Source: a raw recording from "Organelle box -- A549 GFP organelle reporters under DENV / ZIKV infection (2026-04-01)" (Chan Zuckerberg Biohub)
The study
Live human A549 lung adenocarcinoma cells, each well carrying one GFP-tagged organelle marker (SEC61B, TOMM20, EEA1 or CLTA), were imaged in 3D every 6 h on a spinning-disk confocal, either uninfected or after dengue or Zika virus was added, with two replicate wells per condition.

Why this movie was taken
It is one of 17 EEA1 fields from the Zika wells (C5, C6), here C5, in a collection that allows comparison with dengue and uninfected wells. It was not selected for what it shows. Left: GFP-tagged EEA1, an early endosome marker, as a maximum projection that may not span the full cell depth (gamma 0.7; brightest parts can saturate). Right: label-free phase, one plane, reconstructed from brightfield. There are 4 frames, at 0, 6, 12 and 18 h after the first; filming began a few hours after virus was added, at an unstated dose. Scale 0.352 µm per pixel. No channel reports which cells are infected. Cells can move, divide or detach unseen between frames. Bleaching, drift and focus are uncorrected, and fields of one well may overlap.

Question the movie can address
Do the amount, brightness or distribution of EEA1 signal, or the cells' shape, number or attachment, change over 18 h in a Zika-exposed well, and if so, how?

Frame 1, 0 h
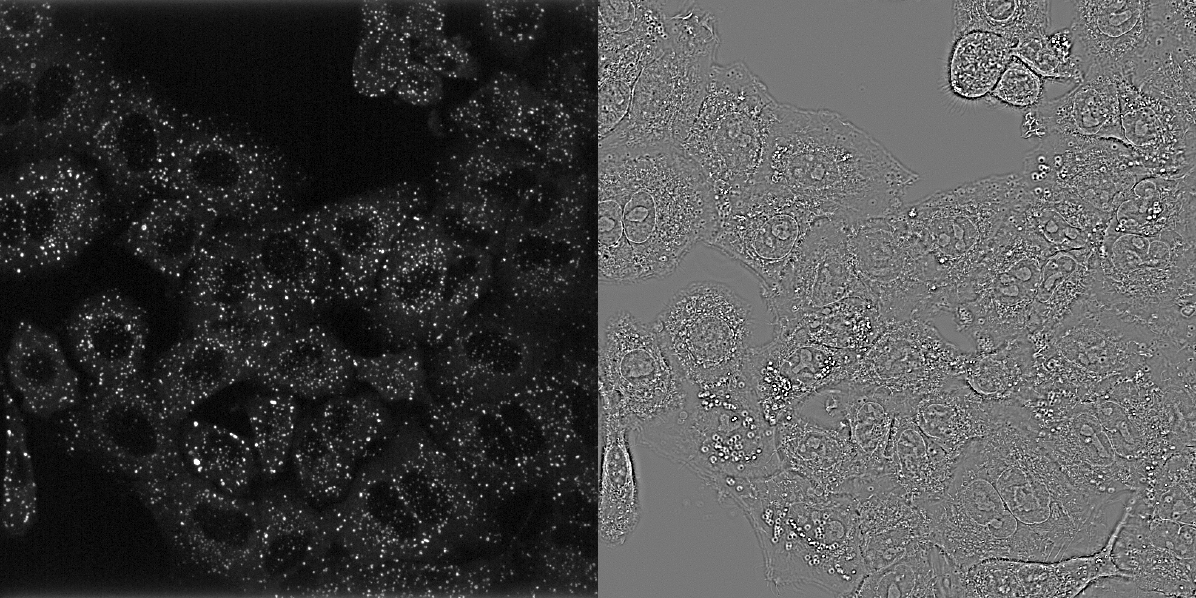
These A549 cells form an epithelial sheet that sorts incoming membrane and cargo through early endosomes. EEA1 is a cytosolic tether that docks on endosomes carrying active Rab5 and the lipid PI3P, and helps them fuse. The tagged protein therefore reports both bound endosomes, seen as puncta, and a faint free pool in the cytoplasm, with nuclei left as dark ovals. In other work, Zika enters by clathrin-mediated endocytosis, fuses from acidifying endosomes and then replicates on remodelled ER. Since virus was added hours ago, much of the first entry has probably passed, so the movie mainly tests whether later infection alters endosomes or cell attachment.

For now the endosomal system looks intact. Nearly every cell holds many small, separate puncta dispersed through the cytoplasm, in some cells gathered around the nucleus. A few cells carry larger, brighter spots, which could be enlarged endosomes or unresolved clusters. Most cells are flat and well spread, with gaps in the sheet. One small group at a gap is rounded, perhaps dividing or loosely attached, and several cells contain clustered refractile granules, perhaps lipid droplets or vacuoles. None of this identifies infected cells, and there is no pre-virus frame, so this is a reference point rather than an uninfected baseline.

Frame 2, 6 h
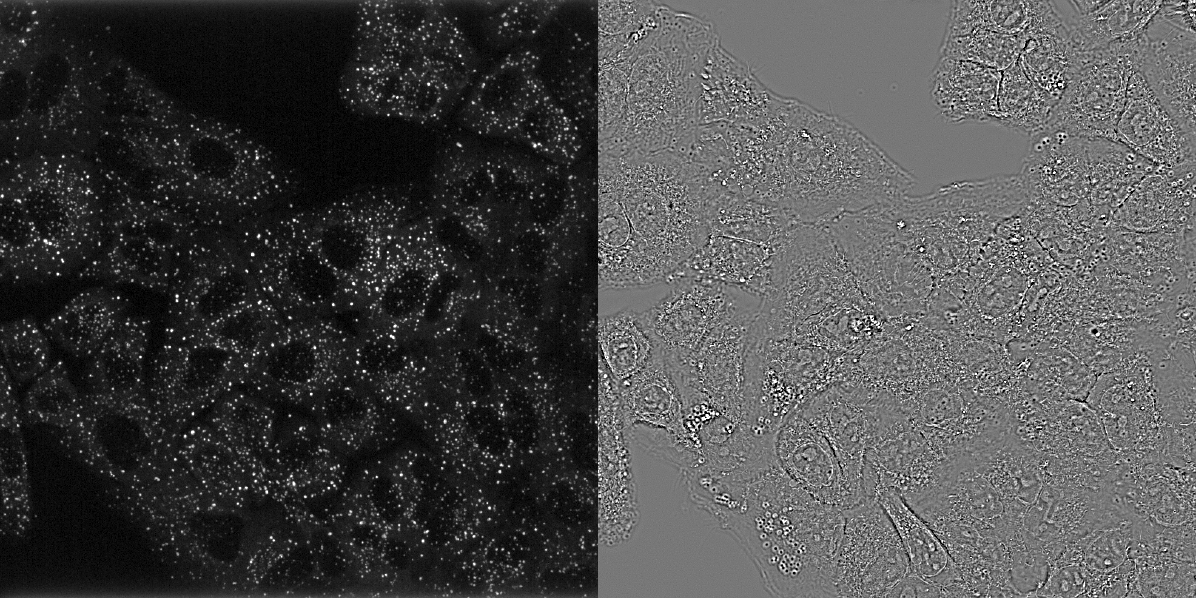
The sheet is consolidating rather than failing: its cells are still adhering and spreading 6 h on. The rounded group beside the large gap has flattened into polygonal cells with close contacts, so its rounding was temporary, fitting recent division or incomplete spreading better than death. The largest gain in contact is near the smaller gap, where cells on facing sides have covered about three-quarters of a bare channel that separated them. Cells in the middle of the sheet have also closed small spaces, and the smaller gap itself has lost about a fifth of its area, while the large gap has lost only about a tenth. Motility, growth and unseen division could all contribute.

The early endosomes keep their basic organisation, with EEA1 still on many separate puncta around dark nuclei, so recruitment to membranes persists. In the central compact cells, the few large, bright spots have given way to smaller, dispersed ones. Clustered endosomes may have separated or large ones matured and shed EEA1, but flattening also reduces overlap in the projection, and cells may have shifted. Refractile granules persist in some cells near the free edge. Nothing here points to a widespread Zika effect on endosomes or attachment.

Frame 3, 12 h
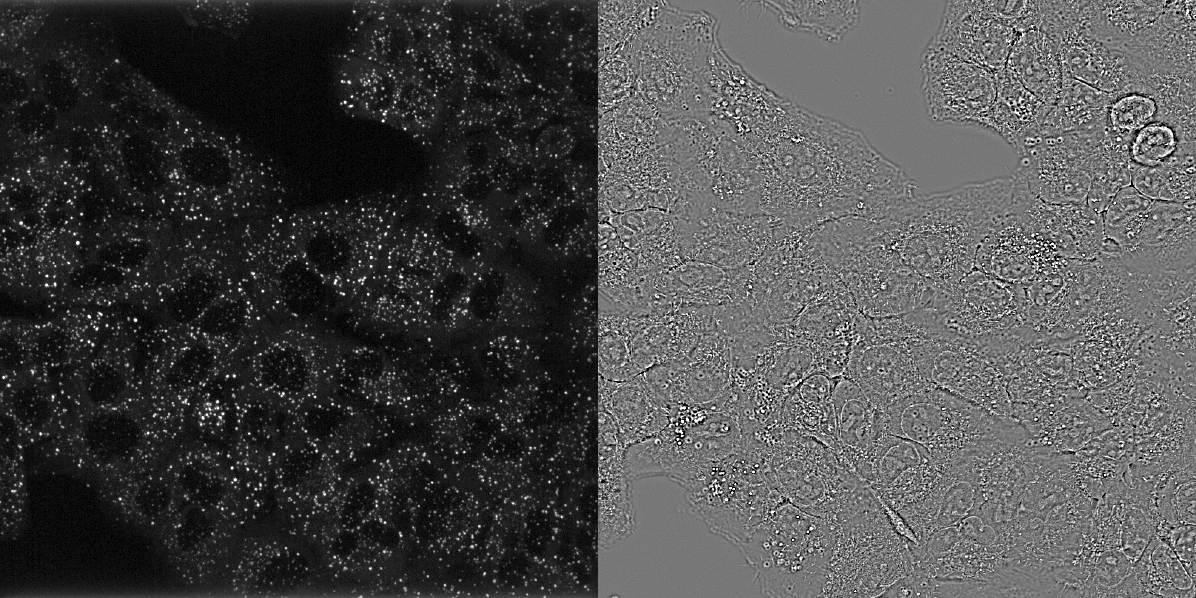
The sheet is still growing inward and gaining contacts 12 h in. Near the smaller gap, cells have sealed the remaining quarter of the bare channel between them. Both open gaps shrink by roughly 15–20%: cells advance into the smaller one, while the once-rounded group spreads into the large one and a new cell edge enters it from outside the field. Two round, phase-bright cells now sit side by side where flat cells lay at 6 h. Their pairing and similar size suggest daughters just after mitosis, which had not yet respread. Two cells detaching or dying would look similar.

Early endosomes keep their discrete, dispersed EEA1 puncta, so Rab5/PI3P-dependent recruitment probably continues. Two cells stand out. In a compact cell in the newly crowded region, bright puncta gather in a tight patch beside the nucleus; its endosomes may have been drawn toward the microtubule-organising centre, or stacked by the cell's compact shape. In the once-rounded group, the cell at the rim of the large gap now carries larger, brighter puncta, and its signal is about 1.5 times that at 0 h although the cell has flattened. Fusion, more uptake or more bound EEA1 could each explain that. Neither cell can be tied to Zika. Granule-rich cells persist, without spreading vacuolation or widespread cell loss.

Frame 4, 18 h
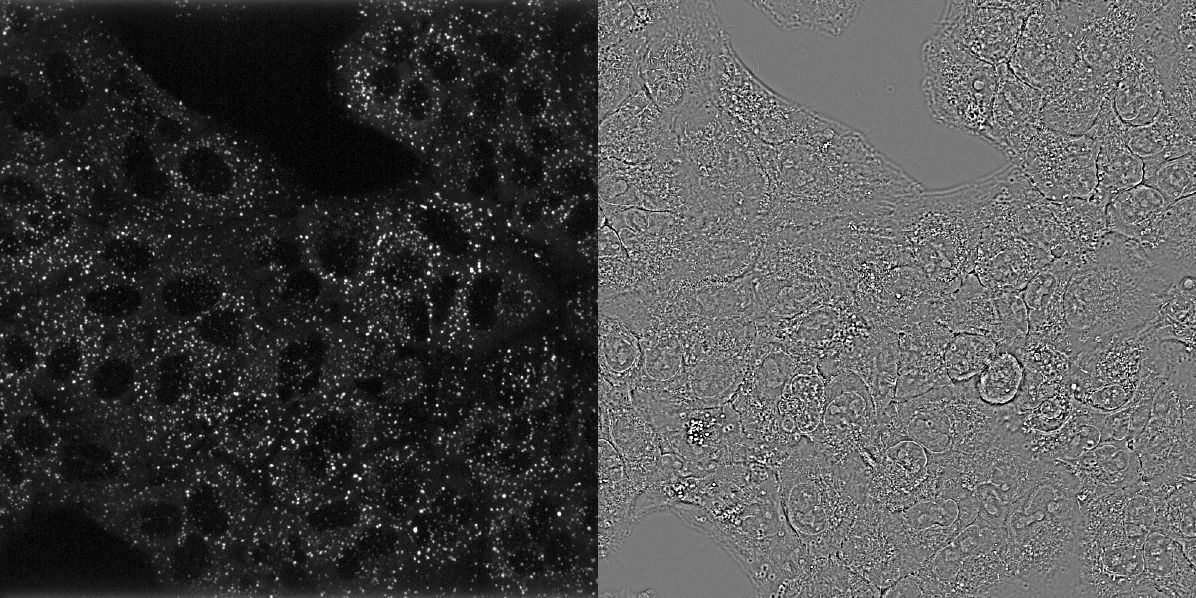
The sheet ends the movie still attached, crowded and filling its gaps. Cells along the smaller gap have advanced into it again, taking about 30% of what was left, while the large gap shrinks by about a tenth and remains open. The round pair seen at 12 h is gone, and flatter, polygonal cells in close contact occupy its place. That favours daughters respreading after mitosis over death, although unseen detachment and replacement remain possible. Another cell has rounded up in mid-sheet, perhaps for division, but one frame cannot separate this from loosening.

Most early endosomes remain small, separate and dispersed around the nuclei, so EEA1 is still being recruited to membranes. The tight patch from 12 h has loosened and dimmed, though its place is still richer in EEA1 than most of the sheet. A compact, granular body with round inclusions now lies there, so simple flattening is less likely; it may be the same cell under stress or an engulfed neighbour, and this one phase plane cannot say which. The bright puncta in the cell at the rim of the large gap persist, so that local enrichment has lasted at least 6 h. Granule-rich cells remain.

Across 18 h, no sustained, field-wide endosome collapse, vacuolation or cell loss appears. Infection may be sparse, early or simply spare this pathway. In other work, Zika-infected A549 cells began rounding only about 24 h after infection (PMC9431523), close to the end of this movie, so intact attachment here does not argue against infection.

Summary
These A549 cells form an epithelial sheet whose early endosomes receive and sort internalised membrane. EEA1 binds endosomes through active Rab5 and PI3P and helps them fuse, so its puncta report membrane recruitment, while the faint haze around dark nuclei is probably free protein. In other work, Zika passes through EEA1 endosomes within minutes, fuses in late endosomes (PMC6500006) and replicates on ER.

At 0 h, most cells were spread, with dispersed puncta. Some carried larger, brighter spots, and a small group was rounded beside the large gap. By 6 h that group had flattened, and the sheet had closed its small internal spaces and most of a bare channel near the smaller gap. By 12 h the channel was sealed and a new cell edge had entered the large gap. A rounded pair at 12 h, probably daughters, was replaced by flatter cells at 18 h. One compact cell's tight endosome cluster had loosened by then, but a cell at the rim of the large gap kept the bright puncta it had gained. Cell cover rose from about 85% to 91% of the field, and EEA1 remained on many small, separate endosomes. Both gaps shrank but stayed open.

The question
Partly. Cell shape and attachment change: rounded cells flatten from 0 to 6 h, and the sheet fills its gaps in every interval, without evident mass loss. Division and inward migration could both contribute. EEA1 stays punctate and dispersed in all four frames. Detected puncta rise only from about 48 to 52 per 1,000 µm² of cell cover, and mean EEA1 signal above background is nearly level. Local changes do occur: the large spots in the central cells at 0 h disappear, the 12 h cluster loosens, and one rim cell brightens about 1.5-fold.

Three uninfected fields from two wells also spread and filled gaps, and uninfected cells also showed rounding and abundant granules, so these features are not specific to Zika. Puncta density rose by about a fifth to a quarter in those fields, against 0–9% in three Zika fields, this one included. The uninfected fields started emptier and the sample is small, so this is a lead, not an effect. Bleaching, focus and cell thickness also limit it. Without infection labels, no change, or lack of change, can be assigned to Zika. In other work, infected A549 cells began rounding about 24 h after infection (PMC9431523), so the movie may end before overt damage.

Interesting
1. Granule-rich cells near the smaller gap persist for 18 h, and at 0 h their granules lack matching large, bright EEA1 spots. They may be lipid droplets, lysosomes or lamellar bodies; A549 cells hold lipid droplets and form multilamellar bodies in long culture (PMC5085087). I am moderately sure they are not mainly early endosomes. Neutral-lipid, LAMP1 and viral-antigen staining would identify them and test a link to infection.

2. The large gap closes unevenly. The rim with the once-rounded group advances throughout, and a new cell edge takes nearly a third of the ground lost, while the long opposite rim barely moves and becomes a smooth, concave arc. Contractile actin along that rim or weak local adhesion could explain it. The difference is clear; the cause is a guess. Imaging actin and myosin more often, with myosin inhibition, would test it.

3. EEA1 brightness and spot size differ between neighbouring cells, and one cell at the large gap brightens and stays bright. Expression level, uptake, cell thickness or infection could contribute. I am confident of the variation but not its source. Labelled-transferrin uptake, full-depth imaging and viral staining of the same cells would separate these.

